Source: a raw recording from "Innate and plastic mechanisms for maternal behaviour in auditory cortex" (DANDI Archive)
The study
Pup-naive virgin female mice can learn to retrieve pups while co-housed with a mother and litter. The authors imaged calcium in excitatory or inhibitory neurons of female auditory cortex during tones, recorded pup calls and calls morphed to be faster or slower, asking how much sensitivity to pup calls is innate and how experience and oxytocin shape it.

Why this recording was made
It is one of many, from different mice and sound sets, for comparing cortical responses across experience and call types. This female (C57BL/6) was co-housed with a mother and litter. Left auditory cortex was imaged in vivo by two-photon microscopy; a calcium indicator (type not recorded) in excitatory neurons brightens as calcium rises with firing. Prototypical calls, with the most common inter-syllable interval, were played (session label lists 71b, j6a, 61f); sound times are not stored. One grey panel, 3.9 frames/s, 58.62 s, cut from raw frames 48-281 of 1220 without selection for content. A 5-frame (1.3 s) running mean and 1.1 px smoothing blur brief events; fine flicker is photon noise. Contrast is fixed; motion and bleaching are uncorrected. Scale is unknown; the view may be rotated or mirrored.

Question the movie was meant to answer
Do excitatory neurons in this field change brightness while prototypical calls are played, and if so, which ones and when?

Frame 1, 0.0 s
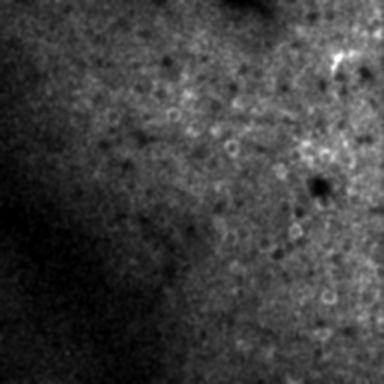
Excitatory neurons of the left auditory cortex fill this field, their cell bodies set in a dense weave of dendrites and axons that also carries the indicator. When such a neuron fires, voltage-gated channels let calcium in, the indicator brightens within a fraction of a second, and the signal then fades over roughly a second as calcium is pumped out. Several somata appear as thin rings around a darker centre, as expected when the indicator stays in the cytoplasm and out of the nucleus, which generally marks a healthy cell. Small dark discs are probably unlabelled cells, such as inhibitory neurons or glia, or nuclei of dim cells; the larger dark hole and dark streaks are probably blood vessels. The broad dark flank may lie under a surface vessel or express little indicator, so silence there would mean little.

Prototypical pup calls will test which of these neurons respond in a female co-housed with a mother and litter. In other work on auditory cortex, responses to a given sound are sparse and vary between trials. For now, a few rings and a cluster of somata near the large hole stand out above the neuropil, but one frame cannot separate recent firing from strong indicator expression, so this serves as the reference state.

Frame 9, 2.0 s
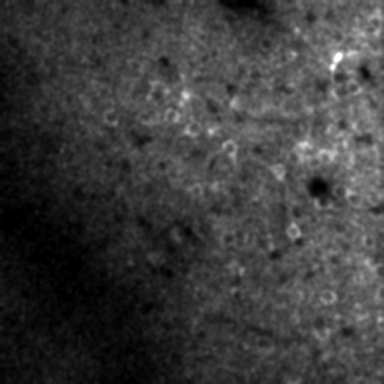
The cortex has probably moved slightly in depth through the imaging plane, so this interval gives no secure sign that neurons fired. Across the field, different parts of cells come into view together: several somata sharpen into rings left of centre and beside the bright process, thin neurites appear near the central ring cell, and one filled soma becomes more angular. These changes build gradually over the two seconds, with a small sideways shift of the whole tissue. Calcium entry can brighten a cell, but it would not redraw so many outlines at once; breathing, posture or locomotion could move the brain this way.

The neuropil also dims a little, which may reflect the new depth or falling activity in its axons and dendrites. The bright process narrows to a bead, most simply because the plane now cuts another part of it. A call response hidden within this movement cannot be excluded. The starting frame is therefore a poor baseline for the newly visible somata.

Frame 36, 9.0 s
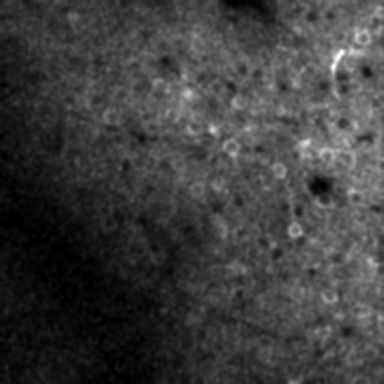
The cortex holds fairly steady for most of this interval, and one neuron may fire weakly near its start. At 2.3-3.3 s a faint soma with a short process shows beside the ring next to the large hole, about a quarter brighter than just before, then fades by 3.8 s while that ring keeps its outline. This could be a small calcium transient in a cell too dim to see at rest, but it is weak, and a slight depth change would also fit.

Between 7.7 and 9.0 s the cortex shifts in depth and slightly sideways, so the late changes are better explained by brain movement than by firing. Across the field at 9.0 s, the filled soma near the vessel-like hole opens into a ring with a dark nucleus, its neighbours separate into individual rings, and the beaded bright process lengthens into an arc. Meanwhile a ring cell left of centre fades. The process had already lost length by 2.0 s, so its return suggests the plane moved back toward the starting depth, supporting the earlier reading of movement.

One soma beyond the bright process appears as a clear ring only at 9.0 s. It could have fired, but it appeared with the shift; fading while its neighbours kept their shape would favour a calcium transient.

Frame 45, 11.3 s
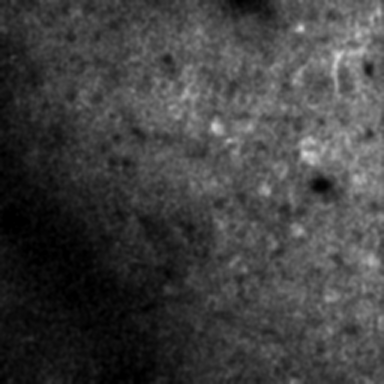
The cortex moves again in depth, by roughly part of a cell body, so this interval mostly shows different slices of the same neurons. The shift is gradual from about 9.7 s and strongest by 11.3 s. The ring cells beside the large hole blur first, then the central ring breaks up and the ring below the hole becomes a soft patch, as expected when the plane leaves the nucleus and grazes cytoplasm. Many small dark discs also vanish while the large hole persists, which fits cell-sized bodies and a vessel crossing several depths.

The soma beyond the bright process fades by about 10.2 s, but its neighbours change shape too, so the test for a calcium transient fails and movement remains the simpler reading. The spot above the central ring swells into a soma-sized patch, the cluster near the vessel brightens, and a soma beside the vessel and a small spot nearer the field's edge emerge. Firing could contribute to any of these, but none can be credited to a pup call while the plane is moving.

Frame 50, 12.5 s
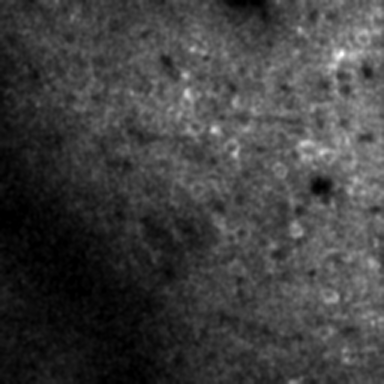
The cortex slides back through the imaging plane, undoing much of the previous displacement, and this reversal strengthens the movement reading. The ring beside the large hole and the central ring re-form first, by 11.5 s. The ring below the hole and one farther from it then sharpen, and the bright cluster opens into adjoining rings by 12.5 s. Dark nuclei with cytoplasmic rims are therefore returning to view in cells that had been cut off-centre.

The soma-sized patch above the central ring shrinks to a spot, while the small soma beside the vessel fades into the neuropil by about 12.0 s. A fade this quick could be calcium clearance, but both cells lose signal as their neighbours regain their outlines, so leaving the plane is simpler. The bright process shortens toward a bead at its bend, much as at 2.0 s, probably because a similar depth has returned. Small beads left of centre also brighten; they could be active neurites, but nothing separates them from the shift. No call response is secure.

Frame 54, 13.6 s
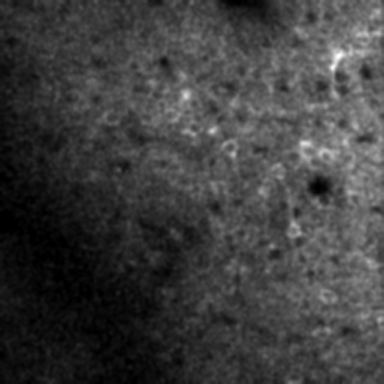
The cortex keeps moving through the imaging plane, so the cells are again being cut at new depths rather than clearly responding to a call. The bright process, a bead at 12.5 s, lengthens steadily into an arc past two dark discs, as it did at 9.0 s, which supports a plane-dependent change. The central ring blurs near 12.8-13.1 s and then re-forms, while small beads above it, a faint ring below it and a ring far beyond the large hole fade.

The soma below the hole becomes angular, and from about 12.8 s a thin neurite runs from it toward the ring beside the hole. This is probably a pyramidal neuron with its apical dendrite lying partly in the plane, which fits the excitatory labelling. A patch beside that ring from 13.1 s, and a faint ring far left of centre from 13.3 s, are new. Either cell could be firing, but both emerge as their neighbours change outline, so neither is a secure call response.

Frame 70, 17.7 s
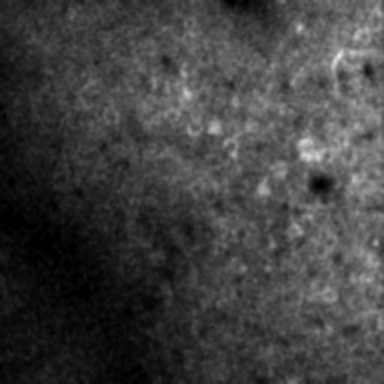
The cortex holds close to one depth until about 16.9 s, then shifts again by 17.7 s. The steadier stretch gives the best candidate calcium transient so far. The cell first seen as a patch beside the ring next to the large hole brightens into an angular soma at 14.3-14.8 s, with a process running toward that ring, then dims by about 16.4 s without returning fully to its starting level. The dark nuclei and vessels match closely between the peak and the dimmer phase, so a brief burst of firing followed by calcium clearance is the better explanation. Calcium would also reveal the process along with the soma, because both carry the indicator. A soma-sized patch beside the ring far below the hole, and a small cell in the left part of the field, brighten at about the same time. A small tilt or depth change is not excluded, and without sound times none of these can be tied to a call.

By 17.7 s the pattern from 11.3 s has largely returned: the spot above the central ring swells to a soma-sized patch, the cluster fills in, the ring below the hole softens and many dark discs vanish. This repeat strengthens the view that those cells were brightened by depth rather than by firing.

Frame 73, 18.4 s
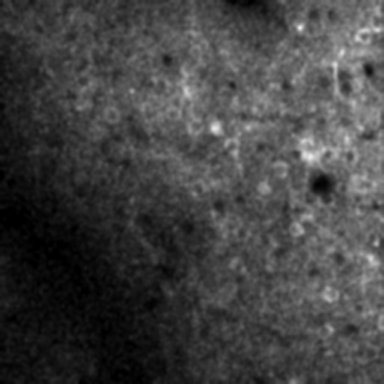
The cortex slides again in depth, mostly by 18.2 s, bringing cell bodies back into view at levels that pass through their nuclei. The rings beside and below the large hole sharpen, the ring farther from it re-forms, and part of the cluster opens from a filled patch into an arc. Many dark discs return together, and a thin dark streak emerges above the cluster, probably a capillary lying along the plane and excluding the cytoplasmic indicator. The bright process loses its side arm while its descending limb straightens, as a tilted neurite would when cut elsewhere.

The candidate cell from 14.3-14.8 s rounds up, dims and loses its process as its neighbours change shape, so this fade is not good evidence of calcium clearance. The spot above the central ring behaves differently from 12.5 s: it becomes smaller but brighter as the rings return. It could be firing, but a compact part of the soma entering the plane would look the same. The ring beyond the bright process also reappears with the shift, so no call response is secure.

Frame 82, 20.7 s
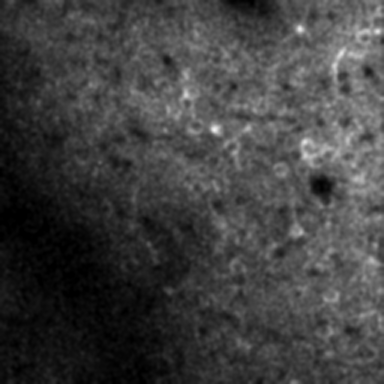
The cortex drifts more slowly through the imaging plane, and most changes still come from where each cell is cut. Part of the bright cluster closes from an arc into a complete ring by about 20.0 s, a ring sharpens beside the bright spot, and a faint ring far left of centre disappears. The soma below the large hole becomes angular again and regains its thin upward neurite, as at 13.6 s, which supports a pyramidal cell with its apical dendrite partly in the plane.

The candidate cell from 14.3-14.8 s fades mostly by 18.9 s, while the ring beside it remains. It is still missing at 20.7 s although its neighbours resemble their 13.6 s state, when it showed as a patch. This leaves some room for real calcium changes, but a small depth mismatch could hide it. The spot above the central ring stays compact and bright for over two seconds, which favours a strongly labelled structure in the plane over a single brief transient, though sustained firing remains possible.

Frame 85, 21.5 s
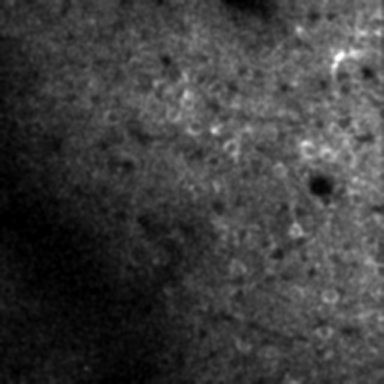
The cortex shifts in depth again, mostly between 21.0 and 21.2 s, so these neurons are cut at a new level with no secure sign of a call response. The central ring closes more completely, the bright cluster resolves into two adjoining rings, and the soma below the large hole opens around a dark nucleus while keeping its thin upward neurite. That opening fits a pyramidal cell now cut nearer its middle. The ring beside the hole fills in instead, and a faint ring far left of centre returns, so cells at different heights change in opposite ways.

The bright process regains its side arm and brightens at its bend as its descending limb shortens. Local calcium could add to this, but the change in shape favours a tilted neurite crossing the plane. The compact spot above the central ring shrinks and dims with the shift, which weakens the case for sustained firing there, although calcium clearance could contribute.

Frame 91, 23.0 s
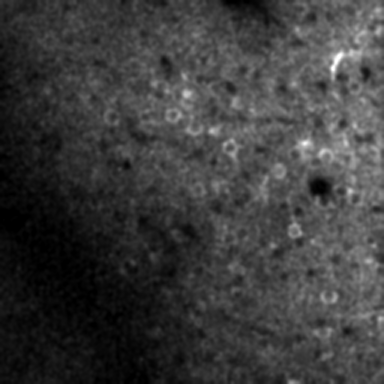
The cortex drifts smoothly back to a depth much like that at 14.3-14.8 s, and the candidate cell seen then becomes visible again. From about 22.3 s it re-forms beside the ring next to the large hole, with the same process pointing toward that ring, and is still visible at 23.0 s. Because the dark nuclei and vessels now match their earlier pattern well, the return fits two readings: a second, weaker calcium rise in a cell too dim to see at rest, or a cell re-entering the plane. Over the same period the ring itself sharpens, rings left of centre become more complete, and the soma below the hole rounds up and loses most of its upward neurite, so some movement is still present.

One cell of the bright cluster collapses from a ring into a patch as its neighbour opens into an arc, fitting somata at slightly different heights. A thin oblique neurite below the bright spot near the upper vessel shows at 21.8-22.3 s and then fades. It could be a process leaving the plane or one whose calcium clears. The probable capillary sharpens as well; unlabelled vessels should not change with neuronal calcium, so this independently supports movement.

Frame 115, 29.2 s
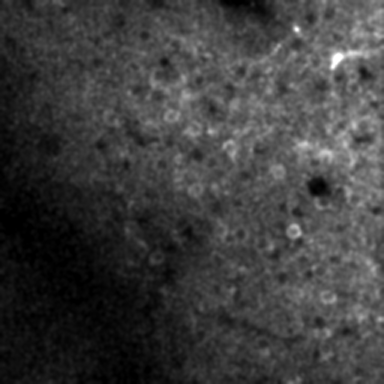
The cortex drifts only slightly until about 28.2 s, and within that steady stretch the candidate cell beside the ring next to the large hole fades by 24.1 s. That ring persists, and the dark nuclei and vessels keep the pattern they had while the cell was visible, so falling calcium is the better explanation. The bright cluster does change shape, so a slight tilt could still contribute.

By 29.2 s the cortex has shifted a little: the probable capillary has vanished and the cluster and the bright spot above the rings left of centre have softened. The thin oblique neurite near the upper vessel reappears with its bright end, as at 21.8-22.3 s, and now looks beaded along its length. It may be re-entering the plane, but calcium rising along an active dendrite or axon would also light it up this way. The bright process thickens at its bend as its descending limb gradually shortens.

The soma below the hole becomes a rounder, brighter ring. It could be firing, but a cut nearer its middle explains both changes.

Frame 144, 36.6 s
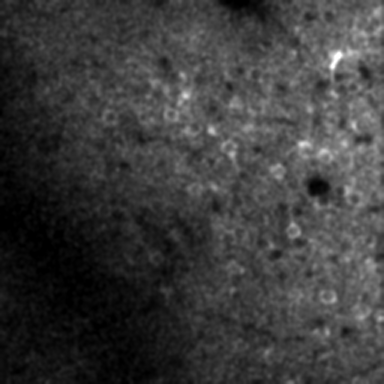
The cortex keeps moving in depth, and no neuron shows a secure response to the calls. Between 29.2 and 30.5 s the probable capillary and the faint ring far left of centre come into view, while the oblique neurite near the upper vessel fades and is lost by 31.7 s. An unlabelled vessel and labelled cells changing together point to a new plane.

The soma below the hole gives the clearest evidence. It stays a round ring until about 32.8 s, then by 35.3 s becomes angular, with a long thin neurite reaching the ring beside the hole, and by 36.6 s that neurite has shortened. This pairing recurs from 13.6 and 20.7 s, supporting a pyramidal cell whose apical dendrite tilts through the plane. Its earlier brightness at 29.2 s therefore need not mean firing.

The spot above the rings left of centre strengthens by 35.3-36.6 s, as the far-left ring sharpens again after fading near 34.0 s. Firing could contribute, but that shared timing favours depth.

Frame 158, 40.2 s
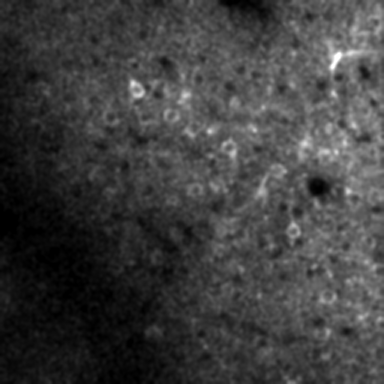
Several excitatory neurons begin to brighten together, in what is probably the first clear calcium event shared by cells across this field. The strongest is a neuron near the upper left of the ring group. It shows as a faint ring from about 38.5 s, then by 40.2 s becomes a much brighter, pointed soma around a dark nucleus. The candidate cell from 14.3-14.8 s rises with it, showing its process toward the ring beside the large hole and a thin tail opposite. A soma deep in the dark flank, the side arm of the bright process and a few small beads also gain signal. Calcium entering during firing would fill somata and dendrites together, so a pointed end or process that was too dim at rest would become visible.

The cortex did move just before. By 38.4 s the central ring breaks up and the ring beside the large hole fills in; the central ring re-forms by 38.9 s. From then on the established rings, dark discs and large hole hold their shape and contrast, with almost no sideways shift, while the active cells continue to rise. Firing therefore explains the rise better than a new depth, although a slight tilt could add to it. The movement may mean the female stirred; in other work, many auditory cortical neurons raise their ongoing activity during locomotion (PMC10499203). No cell can be tied to a call without sound times.

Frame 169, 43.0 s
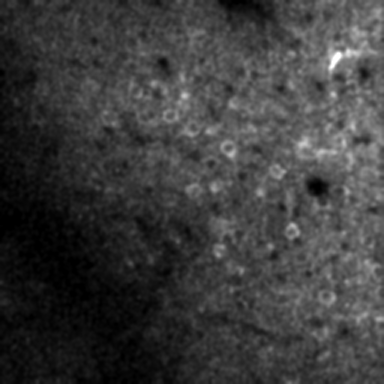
A group of neurons brightens together and then dims, and this is the strongest evidence of firing in the movie. The upper-left neuron peaks at 40.7-41.0 s at nearly three times its brightness before the rise. The candidate from 14.3-14.8 s, with its process and tail, peaks at nearly the same time. So do a soma-sized patch near the central rings, somata at the edge of and within the dark flank, an upward arm on the bright process, and scattered beads and short neurites. The field as a whole brightens by about 8%, as expected if dendrites and axons in the neuropil share the activity.

The cells do not dim in step, which argues against one jump in depth. The upper-left neuron falls most of the way by 42.0 s and then fades slowly to 43.0 s, while the soma at the flank's edge peaks nearer 41.5 s and the candidate shrinks to a spot only by 43.0 s. This fits calcium clearing after different amounts of firing, although the running mean broadens every event. The large hole, dark discs and most established rings keep their contrast through the peak. Those same structures were clearly altered when the cortex moved at 11.3 and 18-20 s.

Some movement remains: the ring beside the large hole re-forms, the patch near the central rings brightens as its neighbouring ring fades, and the neurite above the soma below the hole returns. It can add to individual changes, but does not easily explain so many selective rises. The event could be a response to a call, activity linked to movement, or a spontaneous population event; without sound times these cannot be separated.

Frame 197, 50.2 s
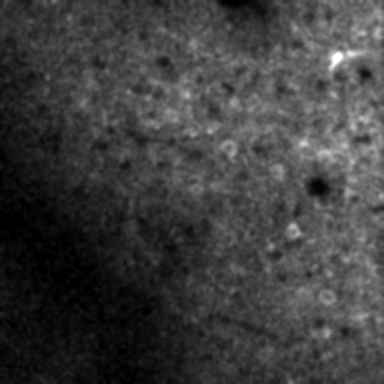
The shared brightening ends early in this interval, and afterwards the cortex mostly shows small movements rather than clear firing. The upper-left neuron, the candidate from 14.3-14.8 s and the soma at the edge of the dark flank reach their resting brightness by about 43.5-44.3 s, while the rings around them remain, as expected when calcium finishes clearing. None of them shows a second clear rise.

The cortex then passes through a similar series of depths twice. Around 43.0 s and again at 47.9 s, the soma below the large hole has a short upright neurite. At 44.3 and 48.9 s, a thin oblique neurite reaches the ring beside the hole, and by 45.3 and 50.2 s it has gone and that ring has become a hazy disc. Unrelated firing would be unlikely to reproduce this sequence of shapes. The oblique neurite could belong to either cell, so its reading as the lower cell's apical dendrite stays open.

By 50.2 s the rings left of centre dissolve and the central ring dims, while the bright process thickens at its bend and the ring far below the hole stays clear. A small sideways shift comes with it. Such uneven loss suggests a tilted or non-uniform shift rather than a shared fall in calcium.

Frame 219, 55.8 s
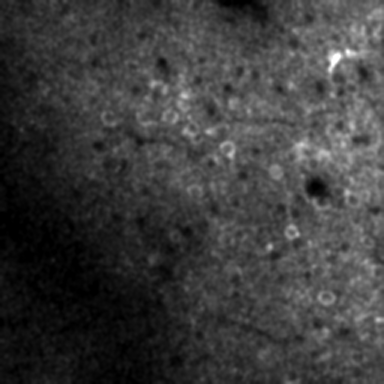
The cortex moves back through the imaging plane, so many neurons lost by 50.2 s are cut again through their nuclei, with no secure call response. Recovery is uneven: the central ring breaks up at 51.2 s and re-forms by 53.0 s, while several rings left of centre recover from 52.0 s but are sharpest at 55.8 s. The probable capillary, faint at 54.0 s, is also clearest then, again linking the recovered outlines to depth.

The cell beside the large hole instead becomes a filled disc. Its earlier dark nucleus suggests the plane now grazes cytoplasm above or below it, although firing could add brightness. The soma below keeps its nucleus and regains an upright neurite.

The upper-left neuron that brightened at 40.2-42 s stays at its resting level throughout. A different cell just beside it brightens along part of its rim at 51.5-52.7 s and fades by 53.0 s. This could be a small calcium rise, but it comes as nearby rings recover, so depth could explain it. The spot above the central ring brightens near 53.0 s, but a thin process appears with it, so depth could explain that too.

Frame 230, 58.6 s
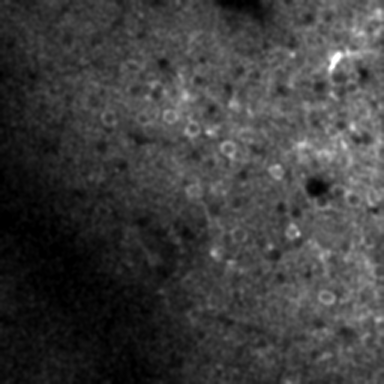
The recording ends as one neuron starts to brighten. A soma-sized patch at the edge of the dark flank rises only in the last half second, at or very near the place where a soma took part in the shared brightening at 40-43 s. Most nuclei and vessels keep the pattern they had at 55-57 s, so a second burst of firing by the same neuron is likely. A faint ring between it and the soma below the hole and a thin neurite above it strengthen too. They could be active with it or newly in the plane, and no decay can be followed.

Small depth changes continue elsewhere. The cell beside the large hole changes from a filled disc to an angular soma with a brighter rim by 57.3 s. This supports the earlier reading that the plane had grazed its cytoplasm, since calcium entry alone would not reshape it. The soma below it becomes triangular by about 57 s, and the probable capillary fades over the same period.

Some excitatory neurons in this field were therefore probably active while calls were reportedly being played, but without sound times neither responsiveness to a call nor silence can be assigned to any cell.

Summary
Excitatory neurons of the left auditory cortex carry a calcium indicator in their cytoplasm. Many somata therefore appear as rings around dark nuclei, within neuropil formed by dendrites and axons. Firing lets calcium in and brightens a cell quickly, and clearance then dims it more slowly.

Two kinds of change occur here. Brain movement through the imaging plane redrew cells across the field: rings broke up by 11.3 s, re-formed by 12.5 s and dissolved again at 17.7-20.7 s, with a sideways shift of the tissue each time. Smaller shifts followed, near 38 and 50 s.

The other change is probably calcium. From about 39 to 43.5 s, with most rings, dark nuclei and the large vessel-like hole unchanged, at least eight somata and processes brightened together. An upper-left neuron rose to nearly three times its earlier brightness at 40.7-41.0 s. A cell beside the ring next to the large hole lit up with its processes, and somata in and at the edge of the dark flank joined. They dimmed at different rates. The cell beside the ring had also brightened alone or with few others at 14.3-14.8 s and more weakly at 22.3-23.4 s. The soma at the flank's edge rose again at 58.1-58.6 s, too late to see any decay.

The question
This movie answers only partly. Some excitatory neurons do change brightness in a way best explained by firing, above all the group active at 39-43.5 s. The evidence is that these changes were selective, peaked at slightly different times, and went beyond what frames with matching anatomy show, whereas the movements at 11.3 and 17.7-20.7 s altered dark nuclei and rings across the field. In another recording from the same female and field, the cell beside the ring brightened in the same angular form and lost about half its signal over 2.5 s while the plane stayed steady, so this cell does show calcium transients. The evidence is weaker for its 14.3-14.8 and 22.3-23.4 s rises, and for the flank soma at 58.6 s. Slight tilt cannot be excluded for any one cell. Sound times are missing, so no rise can be called a response to a pup call, and silence in the other cells shows nothing about their tuning.

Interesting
1. The group of neurons at 39-43.5 s brightened once, together with the neuropil. It could be a response to calls, activity linked to movement, or a spontaneous population event; correlated spontaneous activity is known in mouse auditory cortex (PMC6968873), and sounds in awake rats strongly drive fewer than 5% of neurons at any instant (PMC2214813). Confidence that calcium rose is fairly high; a link to calls is unknown. Motion-corrected raw traces aligned to sound times, with repeated calls and silent trials, would test this.

2. The cortex moved at 37-38.5 s, just before the group brightened. The female may have stirred, run or groomed, and in other work many auditory cortical neurons raise their ongoing activity during locomotion (PMC10499203). The movement is visible; its cause, and any link to the firing, are guesses, and larger movements at 11.3 and 18-20 s were not followed by an event of the same size. Body video, and a calcium-independent marker such as dye-filled vessels to correct depth (PMC7318612), would separate behaviour, displacement and firing.

3. At 40.2-41.2 s, the cell beside the ring next to the large hole has a process reaching that ring and a thin tail opposite, and both brighten and dim with its soma. They are probably its own dendrites, filled with calcium as it fired, but a neurite of the ring cell overlapping it remains possible. Confidence in an elongated structure is fairly high, and moderate in who owns it; contact between the cells cannot be inferred. A fine depth stack or single-cell labelling would trace the processes, and electron microscopy could look for synapses.

